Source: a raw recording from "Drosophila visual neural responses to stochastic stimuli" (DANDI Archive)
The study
The authors changed ion channel expression in single cell types of the fly motion-detection circuit to ask how the timing of excitatory and inhibitory inputs sets speed tuning. T4 (light edges) and T5 (dark edges) are direction-selective; T4 receives excitation from Mi1 and Tm3 and inhibition from Mi4 and CT1.

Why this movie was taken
It is one of many recordings across genotypes, made to compare T4/T5 responses between manipulated and control flies. This living female overexpresses the potassium channel slowpoke in Tm3. T4 and T5 in the optic lobe carry GCaMP6f (brighter when calcium rises), imaged by two-photon at 930 nm. Left: fluorescence, fixed contrast. Right: dF/F against each pixel's 25th percentile in the clip, from -100% (black) to +505% (white). The clip covers 0 to 59.69 s, the opening part of a longer recording; each of 195 frames averages 4 raw frames (about 0.31 s, taking 13 Hz as the true rate; the series header says 3 Hz). Visual stimuli were used, but their identity and times here are not stored. Scale unknown. Stored frames appear motion-corrected; 289 of 780 raw frames were moved back after large shifts, so black margins, jumps and partial-frame edges can be artefacts. Horizontal stripes or uniform flicker are probably stray stimulus light.

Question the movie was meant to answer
How does T4/T5 calcium activity behave during visual stimulation when slowpoke is overexpressed in Tm3?

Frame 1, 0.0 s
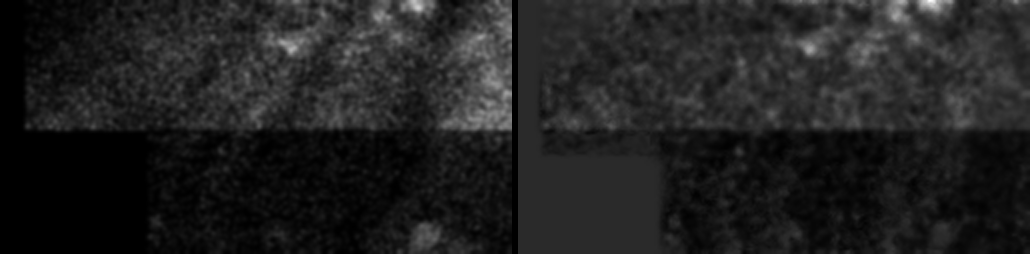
T4 and T5 neurons are the fly's first strongly direction-selective cells. Photoreceptor signals pass through the lamina and medulla. T4 then compares the timing of Mi1 and Tm3 excitation with Mi4 and CT1 inhibition to detect moving light edges, while T5 uses a separate set of inputs for dark edges. In earlier anatomical work, both types send axons to four lobula plate layers, one per preferred direction. Slowpoke is a calcium-activated potassium channel, so extra slowpoke in Tm3 should repolarize that cell sooner and probably shorten its excitation of T4. T5, which lacks this direct input, offers a partial internal comparison. GCaMP6f reports the calcium result in T4/T5, not Tm3's voltage.

At the start, the labelled neuropil glows weakly and diffusely, as expected of densely packed neurites near resting calcium, with a few brighter clumps that probably are groups of terminals or neurites. The clumps near the upper edge also stand out in dF/F, so calcium there may be raised, but one frame cannot separate a response from tissue displacement. The sharp drop across the lower half is a correction or stray-light step, not silenced cells. Whether a stimulus is on is unknown.

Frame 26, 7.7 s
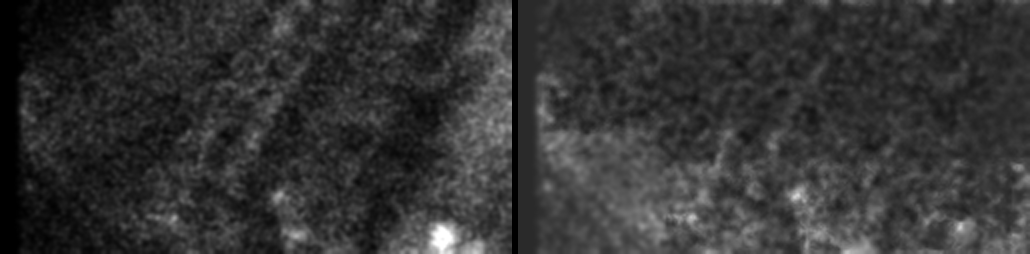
T4/T5 neurites in the upper neuropil probably give a few brief calcium responses in the first two seconds and then stay near rest until 7.4 s. A clump at the top of the central strand is intensely bright in GCaMP6f and dF/F from 1.2 to 1.5 s and is gone by 2.8 s. A compact spot flashes lower down, between that strand and the dark gap beside the bright neuropil band, at 1.8 s and is fading by 2.2 s. The spot does not travel with the strand, so calcium is likelier than displacement there. The clump lies at the edge of a shifting view and is less certain.

The standing architecture then dominates: roughly parallel oblique strands, probably neurite bundles or layered arbors, beside the band. The raised dF/F along a strand and the band's border around 2.5 to 5.2 s is best explained by the sideways shift of the tissue at that time, because no site gains brightness relative to its neighbours. The large clump near the lower edge is bright as soon as it returns at 4.0 s and stays so, as expected of dense labelling or high resting calcium. At 7.7 s a small low spot brightens slightly, possibly the first sign of a new response. An effect of slowpoke cannot be judged.

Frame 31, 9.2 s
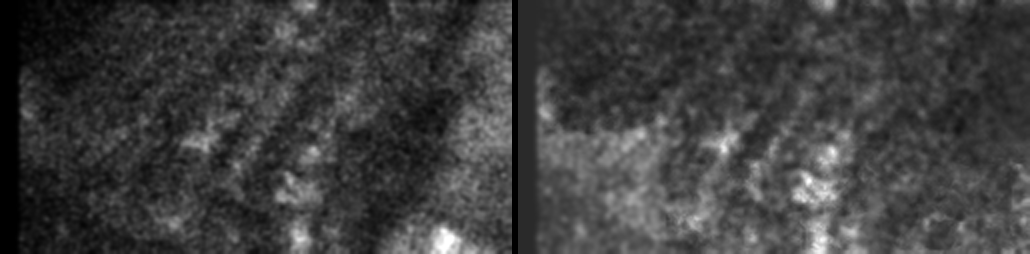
T4/T5 neurites now show their first strong calcium response with the view steady, confined to small groups rather than shared across the neuropil. Between 7.7 and 8.0 s, GCaMP6f brightens sharply at a compact cluster low between the central strand and the dark gap, and in a second group low on the strands farther from the bright neuropil band. The large bright clump keeps its place and brightness and the band changes little, so tissue displacement or stray light is an unlikely explanation.

Activity in the second group then moves up its strands: the low branches fade from 8.6 s as a spot farther up brightens and stays bright to 9.2 s. Above the compact cluster, which stays strong with only slight weakening, a weaker patch appears higher up beside the gap by 8.9 s. Since T4/T5 terminals map visual space, this ordered progression fits contrast moving across neighbouring parts of the map better than independent local flicker, although the visual direction is unknown. The slow fading partly reflects GCaMP6f's decay.

Strong responses therefore persist despite extra slowpoke in Tm3, but T4 and T5 are not separable here, and any change in timing needs control flies.

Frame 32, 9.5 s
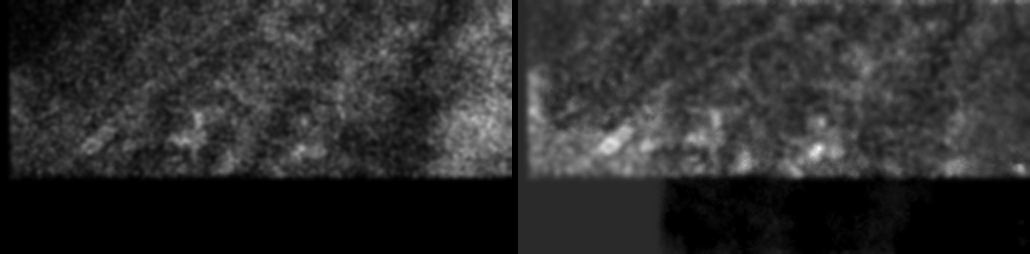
A further T4/T5 neurite group has probably raised its calcium: a short oblique segment, parallel to the strands and far from the bright neuropil band, now stands out in both GCaMP6f fluorescence and dF/F. The view jumped between frames, but the segment was already brightening at 9.2 s, before the jump, and has about doubled since 8.9 s. A calcium rise is therefore likelier than a different neurite brought into focus, though it must persist once the view settles.

The compact cluster and the spot on the strands farther from the band remain active but are displaced and partly cut off, so their peaks cannot be compared reliably. Higher up beside the dark gap, the patch first seen at 8.9 s persists and weak signal now reaches closer to the band, continuing the upward spread of the last second. The large clump and lower terminals are lost with the missing image area, not silenced. The pattern fits local groups being driven in turn, but this interval says nothing about slowpoke's effect on Tm3 timing.

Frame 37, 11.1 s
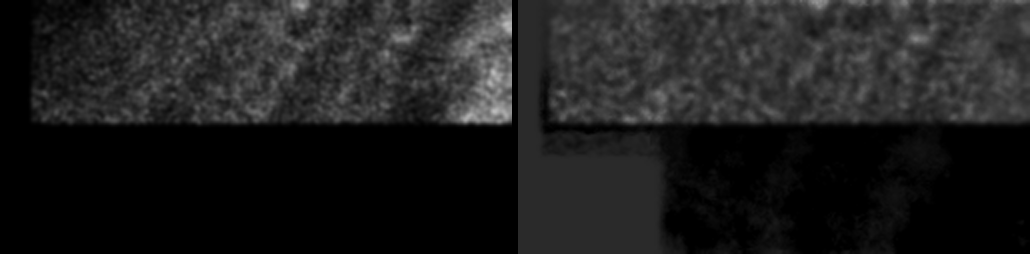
Calcium activity in T4/T5 is travelling along the strand beside the dark gap, away from the lower neuropil. A patch there brightens at 9.8 s, dims at 10.2 s as a second spot farther up and closer to the bright neuropil band peaks, and that spot then weakens from 10.5 s. The active zone moves steadily up the visible strand from 9.5 to 10.8 s, continuing the upward spread seen since 8 s.

The oblique segment that appeared at 9.5 s stays in place and bright through 10.2 s, so it was probably a real response. The visible part of the compact cluster also holds its brightness to 10.2 s, while the spot on the strands farther from the band fades a little.

Neighbouring landmarks hold their positions from 9.5 to 10.2 s, so this hand-over is unlikely to be sideways tissue shift. It fits visual contrast moving over successive parts of the retinotopic map, with a decay GCaMP6f could follow; its direction in the fly's visual field is unknown.

By 11.1 s the visible neurites are near baseline, with only faint remnants. The oblique segment and compact cluster are cropped away, so their decay is unseen. Slowpoke's effect on timing remains untested.

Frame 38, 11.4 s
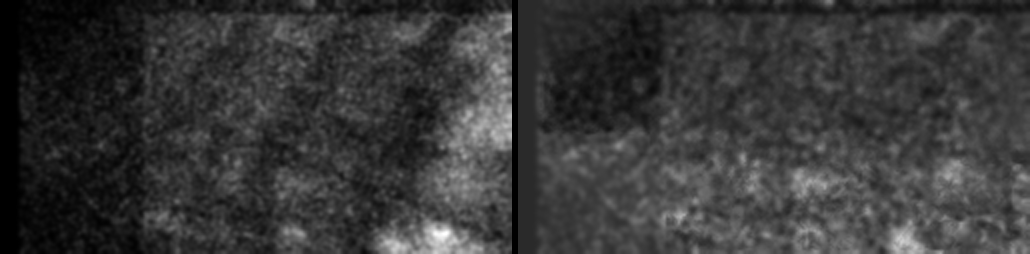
T4/T5 neurites are mostly back near rest, with one soft exception. The lower neuropil is back in view, and nothing in it matches the sharp, bright oblique segment or compact cluster of 10 s. That decay, hidden at 11.1 s, has therefore largely run its course within about 1.2 s of the last activity, a pace that mixes falling calcium with GCaMP6f's own decay. A diffuse patch low between the central strand and the dark gap is still clearly brighter than it was before the 8 s response. It could be a remnant of the compact cluster or a new rise, and must change further to be told apart.

The middle of the neuropil band is roughly a third brighter than at 8 s, while the large clump is not. Its neurites may therefore be carrying raised calcium as well, although a small focus shift could do the same. The clump's strongest dF/F lies on one flank, which suggests displacement more than activation. Higher dF/F across the lower half follows the returned image area, so it is not a shared T4/T5 response. Nothing here tests slowpoke's effect on Tm3.

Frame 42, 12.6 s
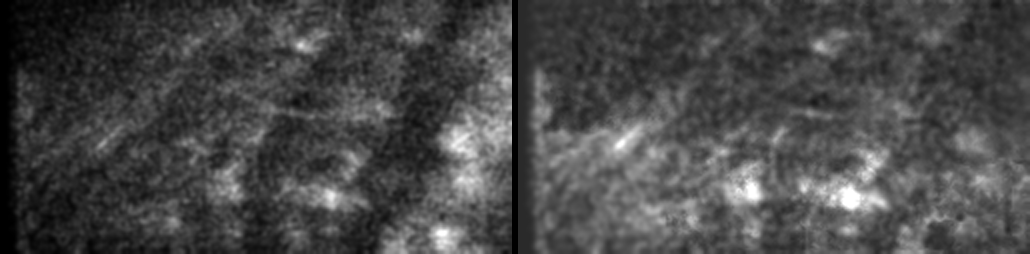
T4/T5 neurites start a new and larger round of local calcium responses after the brief lull at 11.4 s. A short oblique strand segment far from the bright neuropil band is brightening at 11.7 s and is strongest at 12.3 to 12.6 s. A patch low between the central strand and the dark gap builds more slowly over the same time, from a soft patch at 11.7 s to an elongated cluster at 12.3 s, and is brightest at 12.6 s, about twice its starting level. The large clump holds its position and brightness, so sideways shift does not explain this build-up.

A second compact cluster joins at 12.3 to 12.6 s, and a spot near the upper edge at 12.6 s, so activity spreads upward as it grows. The middle of the band also brightens, to about half above its 8 s level by 12.3 s, with distinct lobes standing out. Its terminals may share in the response, but a thin transverse neurite comes into view at 12.6 s, so a small focus shift may contribute.

The sequence fits contrast reaching successive parts of the retinotopic map. Repeated activity shows that Tm3 slowpoke overexpression does not abolish T4/T5 signalling overall; T5 may account for some of it.

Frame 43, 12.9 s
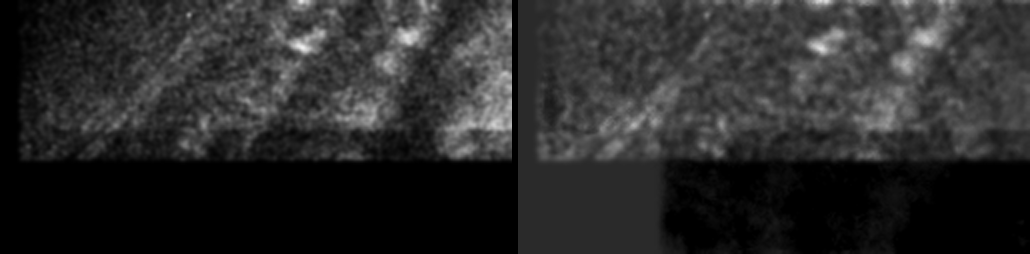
T4/T5 calcium activity probably continues in the upper neuropil, where the compact cluster that lit up near the upper edge at 12.6 s keeps its place and stays at least as bright in both fluorescence and dF/F. That makes a local response more likely than a one-frame artefact. A site on the strand beside the bright neuropil band, only faint at 12.6 s, now shows as two clear spots. This may be calcium rising in neighbouring neurites, as in the earlier hand-overs between sites.

This second rise is less certain, because the transverse neurite has vanished, the band's texture has changed and the distant strands look different, all consistent with the brain moving in depth. The oblique segment no longer stands out along its strand, but calcium decay and defocus cannot be separated. The two active lower clusters are lost with the missing image area, not silenced, so their time course is unknown. Slowpoke's effect remains untested.

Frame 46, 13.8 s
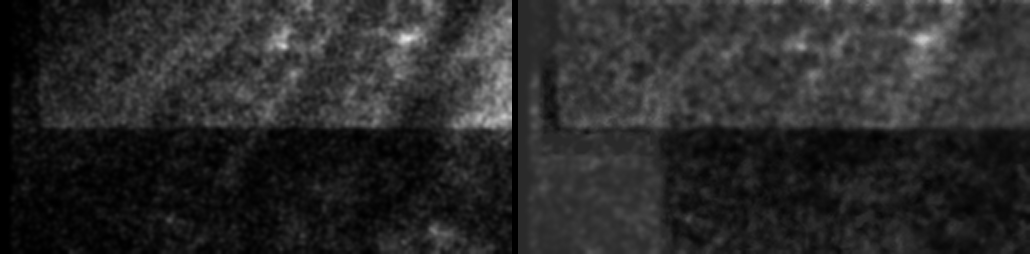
T4/T5 calcium activity along the strand beside the dark gap peaks and then retreats toward the strand's upper end, making the uncertain rise in the last note more likely a real response. At 13.2 s the upper spot, the one below it and a broader patch farther down are all bright. The two lower sites peak then and weaken from 13.5 s; by 13.8 s they have lost most of their rise while the upper spot is still near its peak. The band and dark gap hold their places from 13.2 to 13.8 s, so sideways shift is unlikely, though a depth change could contribute.

With the lower clusters active at 12.6 s, this continues the upward order of the earlier response at 8 to 10.5 s, as contrast crossing the retinotopic map would produce. The upper spot was, however, already bright at 12.9 s, so the order is clearer in the fading than in the onset.

The compact cluster near the upper edge fades as a neighbouring spot appears at 13.5 s and persists, dimmer, at 13.8 s. The returning lower neuropil is dim from partial frame coverage, so its activity cannot be judged. Slowpoke's effect remains untested.

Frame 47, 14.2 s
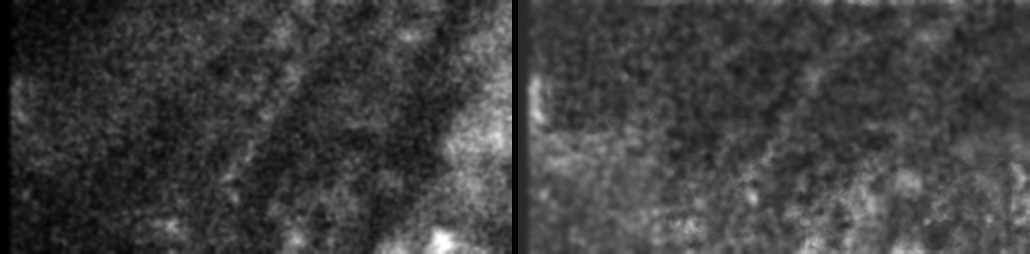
T4/T5 neurites in the upper neuropil are settling back toward baseline. The upper spot on the strand beside the bright neuropil band, and the spot that succeeded the compact cluster, were both still distinct at 13.8 s and are now faint in fluorescence and dF/F. The thin strand between them and the edge of the band keep their places, so sideways shift does not explain the loss. A drop within one 0.3 s step is plausible for GCaMP6f as calcium is cleared, though a small focus change could add to it.

The lower neuropil is back in view, and neither cluster active at 12.6 s stands out as it did then, so those responses have probably decayed unseen within about 1.6 s. The patchy dF/F there, including a few spots low on the strand, mostly follows restored image area and needs to persist before counting as activity. The large clump remains bright, as expected of its high standing signal. Local responses are again brief, but slowpoke's effect on timing remains untested.

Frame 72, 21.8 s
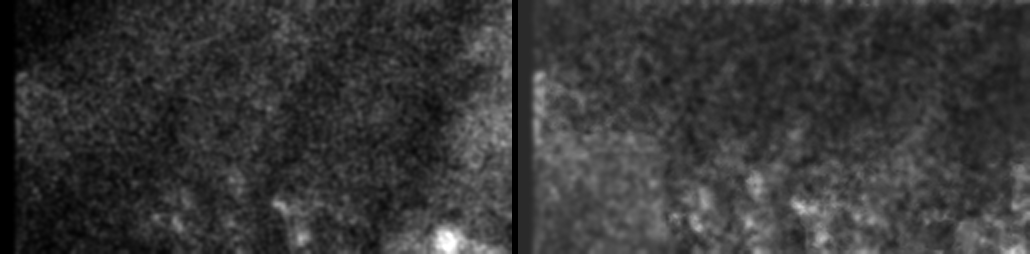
T4/T5 neurites settle to near rest for about five seconds, with only weak, brief local signals afterwards. A faint low patch beside the dark gap outlasts the earlier response until about 14.8 s, then little changes from 15.4 to 20.3 s. Spots low on the central strand remain visible on and off through this lull, most clearly at 14.5 to 15.1 s and again around 16 and 17.5 s. They are probably standing structure drifting through focus, with perhaps slight activity. The large clump stays bright, so the quiet is not signal loss. A pause or an unchanging stimulus could explain it, but stimulus timing is unknown.

At 20.6 s the lower end of the central strand brightens by about half in one frame and is back near baseline by 21.2 s, with the clump and band in place, so a short calcium rise is likelier than sideways shift. At 21.8 s a small elongated cluster nearer the clump stands out. These signals occupy a far smaller area than the rounds at 8 to 14 s. They may mean weakly driven retinotopic sites, though the strand has blurred and a depth change may contribute. Slowpoke's effect on timing remains untested.

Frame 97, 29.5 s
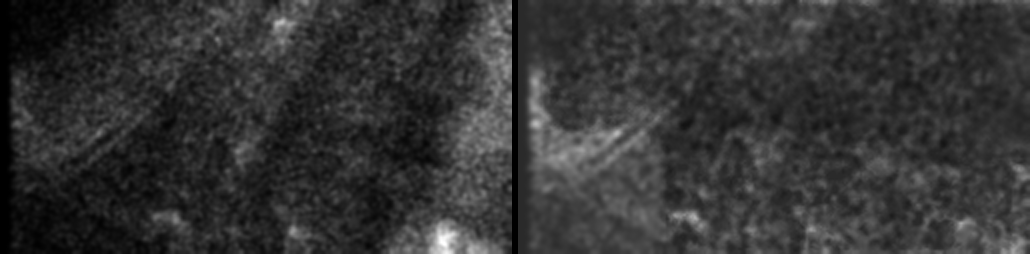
T4/T5 neurites produce another strong travelling calcium response, beginning at 24.6 s after a few weak local signals. A bent group low on the central strand lights up at 22.8 to 23.1 s, with a patch beside the dark gap, and both are weak by 24.0 s. At 24.6 s a compact cluster on the strand farthest from the bright neuropil band brightens intensely. By 25.2 s activity has moved up that strand, by 25.8 s it lies near the upper edge, and it is gone by 26.5 s. A broad patch beyond the oblique lines rises with it and shifts the same way. The clump and band stay in place, so this is contrast probably sweeping across the retinotopic map, not tissue shift.

Sites on the gap-side strand join from 24.9 s, and its low part stays active until about 27.4 s, so not all sites follow the upward order. A compact spot on the central strand is bright from 26.2 s, becomes elongated at 28.0 to 28.3 s and is faint by 29.5 s.

The thin oblique lines, visible from 24.3 s, persist and sharpen into a pair. They are probably neurites drifting into focus, so their raised dF/F need not mean calcium. Slowpoke's effect on timing remains untested.

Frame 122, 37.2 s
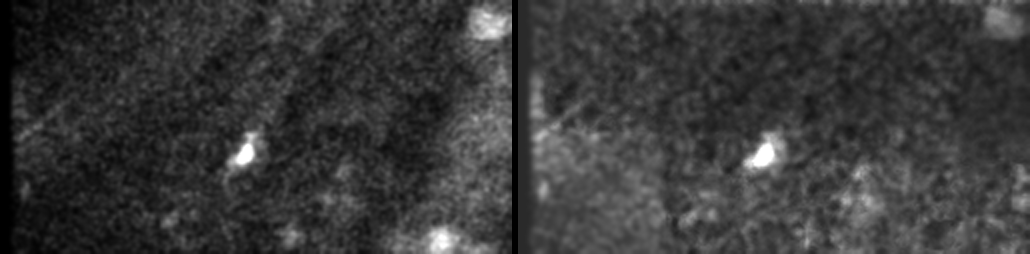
T4/T5 neurites go through another strong round of calcium responses, in which activity this time travels down the central strand. After weak signals at 29.5 to 30.5 s, a spot high on that strand is brighter from 30.8 to 32.0 s, perhaps through focus. At 32.3 s a ring-like group lights up low on the strands farther from the bright neuropil band. At 32.9 s the upper central strand flares, and by 33.2 s two compact spots appear beside it. The bright stretch then moves steadily down to the strand's lower end by 34.8 s. Signal nearer the large clump shifts downward too, to a cluster that peaks near 34.5 s and is nearly silent by 36.0 s. The clump and dark gap stay in place, so contrast crossing the retinotopic map is likelier than sideways shift. Its course in the tissue is opposite to the upward progressions at 8 to 10.5 and 24.6 to 26 s.

A site partway along the central strand, where a compact spot stood at 27 to 31 s, dims by 35.4 s, returns at 36.0 s and is intense at 37.2 s. The dip favours repeated drive of the same terminals.

A patch high in the band doubles in brightness from 35.4 to 37.2 s, through focus or raised calcium. Slowpoke's effect on timing is untested.

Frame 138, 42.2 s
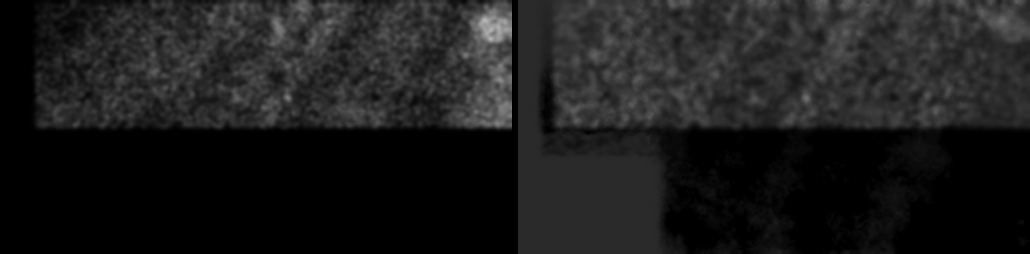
The T4/T5 terminals that were so active on the central strand return to near rest, ending this local response. Their GCaMP6f signal is far dimmer by 38.2 s, when it outlines an elongated stretch of strand. It lingers as a short bent segment at 38.8 s and is almost gone by 39.7 s. A weaker cluster nearer the large clump rises again at 37.5 to 37.8 s and also fades by 38.5 s. The clump remains bright, so signal loss is unlikely to account for this. Probably the drive ended and calcium was cleared, with GCaMP6f's own decay slowing the visible fall. The oblique lines far from the band fade at 38.8 s and return at 39.7 s, so small depth changes could have altered the site's shape and brightness.

The patch high in the band behaves differently: it keeps brightening to about 39 s and loses over a third of its peak by 42 s, while a second patch beside it appears at 38.8 s and is gone by 40.6 s. These changes over seconds could be slow focus drift or sustained calcium in band neurites.

A weak spot farther down the central strand at 41.2 s may be new activity, but the lower neuropil is missing at 42.2 s, so it cannot be confirmed. Slowpoke's effect on timing remains untested.

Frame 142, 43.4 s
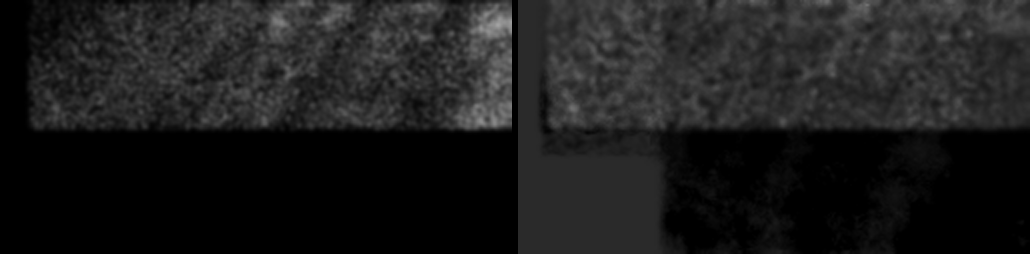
T4/T5 neurites show one more small, brief local calcium signal and then little clear activity. When the lower neuropil returns at 42.5 s, a compact site low on the central strand is bright in GCaMP6f, with a modest rise in dF/F. It is near its earlier level by 42.8 s and cannot be made out at 43.1 s. This makes the weak spot suspected at 41.2 s more credible as activity, though whether it is the same site is uncertain.

A second spot, between that strand and the large clump, is a different matter: it has been in the same place in most frames that show this region since 4 s, so it is probably standing structure rather than a response, and its dimming at 43.1 s fits the blur seen across the strands.

The clump stays bright, so general signal loss is unlikely. Calcium clearance is plausible for the strand site, but focus change may hasten its apparent decay. The dF/F rise along the band's edge at 43.1 s more likely reflects displacement. By 43.4 s the lower sites are again outside the view, and the upper neuropil shows no strong response. Slowpoke's effect on timing remains untested.

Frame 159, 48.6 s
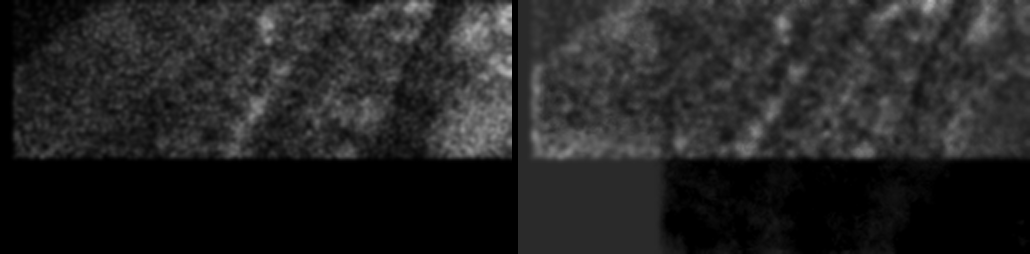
T4/T5 neurites remain mostly quiet, with small, weak calcium signals possible along the central strand. Three separate spots stand out there at 45.2 s after a dim view at 44.3 s, though their dF/F is modest. When the lower neuropil briefly returns at 46.2 s, two compact spots are bright between the lower end of this strand and the large clump. The lower of them is the spot that has stood there for most of the clip, so only the smaller one above it could be new, and both are then dimmed and cropped away. The shift also sharpens the oblique neurites, so dF/F elsewhere need not mean calcium.

The spot high on the strand is about half brighter from 45.2 s than at 44.3 to 44.9 s and stays raised, with fluctuations, to 48.6 s, when a thin beaded stretch below it also appears. Repeated local drive could do this, but the dark gap beside the band sharpens too, so the strand may simply have come back into focus. Nothing matches the intense site of 37.2 s. Weak responses cannot be blamed on slowpoke without stimulus times and control flies.

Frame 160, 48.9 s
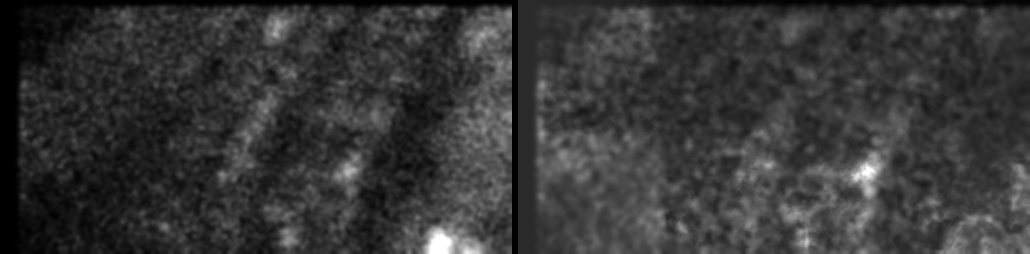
A small group of T4/T5 terminals on the strand beside the dark gap is probably in a local calcium response, the clearest since the low central-strand site of 42.5 s. With the lower neuropil back in view, this site is compact and bright in GCaMP6f, and its dF/F exceeds that of its surroundings, with a weaker extension down the strand. A spot in about the same place was already visible at the cropped edge at 48.6 s, so the response may have started earlier, and its onset cannot be timed.

The high spot and the elongated stretch of the central strand persist in fluorescence, but their dF/F is now weak. That favours standing structure in focus over the repeated drive considered in the last note, without excluding slow calcium changes. The fainter spot lower down, between that strand and the large clump, has held that place for most of the clip and is no brighter now, so it is probably standing structure too. The clump's dF/F forms a rim, as expected from displacement rather than activation. Slowpoke's effect on timing remains untested.

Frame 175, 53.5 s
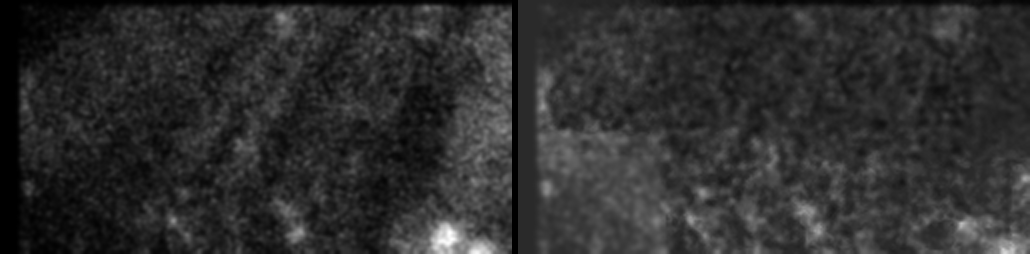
The T4/T5 response beside the dark gap spreads briefly to the neighbouring strand and then ends. At 49.2 s a second compact site brightens low on the central strand, with weaker spots below it, while the gap-side site is already past its peak. Both have faded by 49.8 s and are near baseline by 50.5 to 51.1 s. The large clump stays bright and the dark gap stays recognizable, so general signal loss is unlikely. Falling calcium and GCaMP6f decay probably dominate, although blurring of the strands suggests some depth change.

The spot high on the central strand is brightest from 49.2 to 50.5 s and loses about a third of its brightness by 51.1 s, so it is not constant; focus drift and slow calcium change both remain possible.

The low spot between the central and gap-side strands persists to 53.5 s, as does another farther from the band. Such steadiness favours standing structure; the first looks longer at 53.5 s, which needs to persist to count as activity. A faint ring-like patch between the strands at 51.1 to 52.0 s may be a weak response. Without stimulus times, this quiet cannot be attributed to slowpoke in Tm3.

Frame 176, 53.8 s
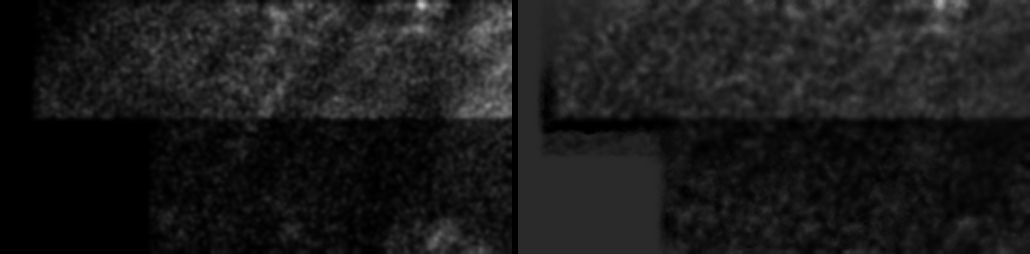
A small group of T4/T5 neurites high in the neuropil, between the central strand and the bright band, may be starting a local calcium response. A faint patch there at 53.5 s is now joined by a compact, brighter spot at the edge of the view, and both GCaMP6f fluorescence and dF/F rise. The high spot on the central strand gets no brighter and looks blurred, so the change is not shared by all neurites. However, the view has shifted and the band has a more streaked texture, so the spot could be a neurite brought into view or focus; it needs to persist to count as a response.

The lower terminals have not fallen silent: the large clump, bright throughout, dims along with everything around it, as partial frame coverage would cause. The lengthening of the low spot at 53.5 s therefore cannot be checked. Slowpoke's effect on timing remains untested.

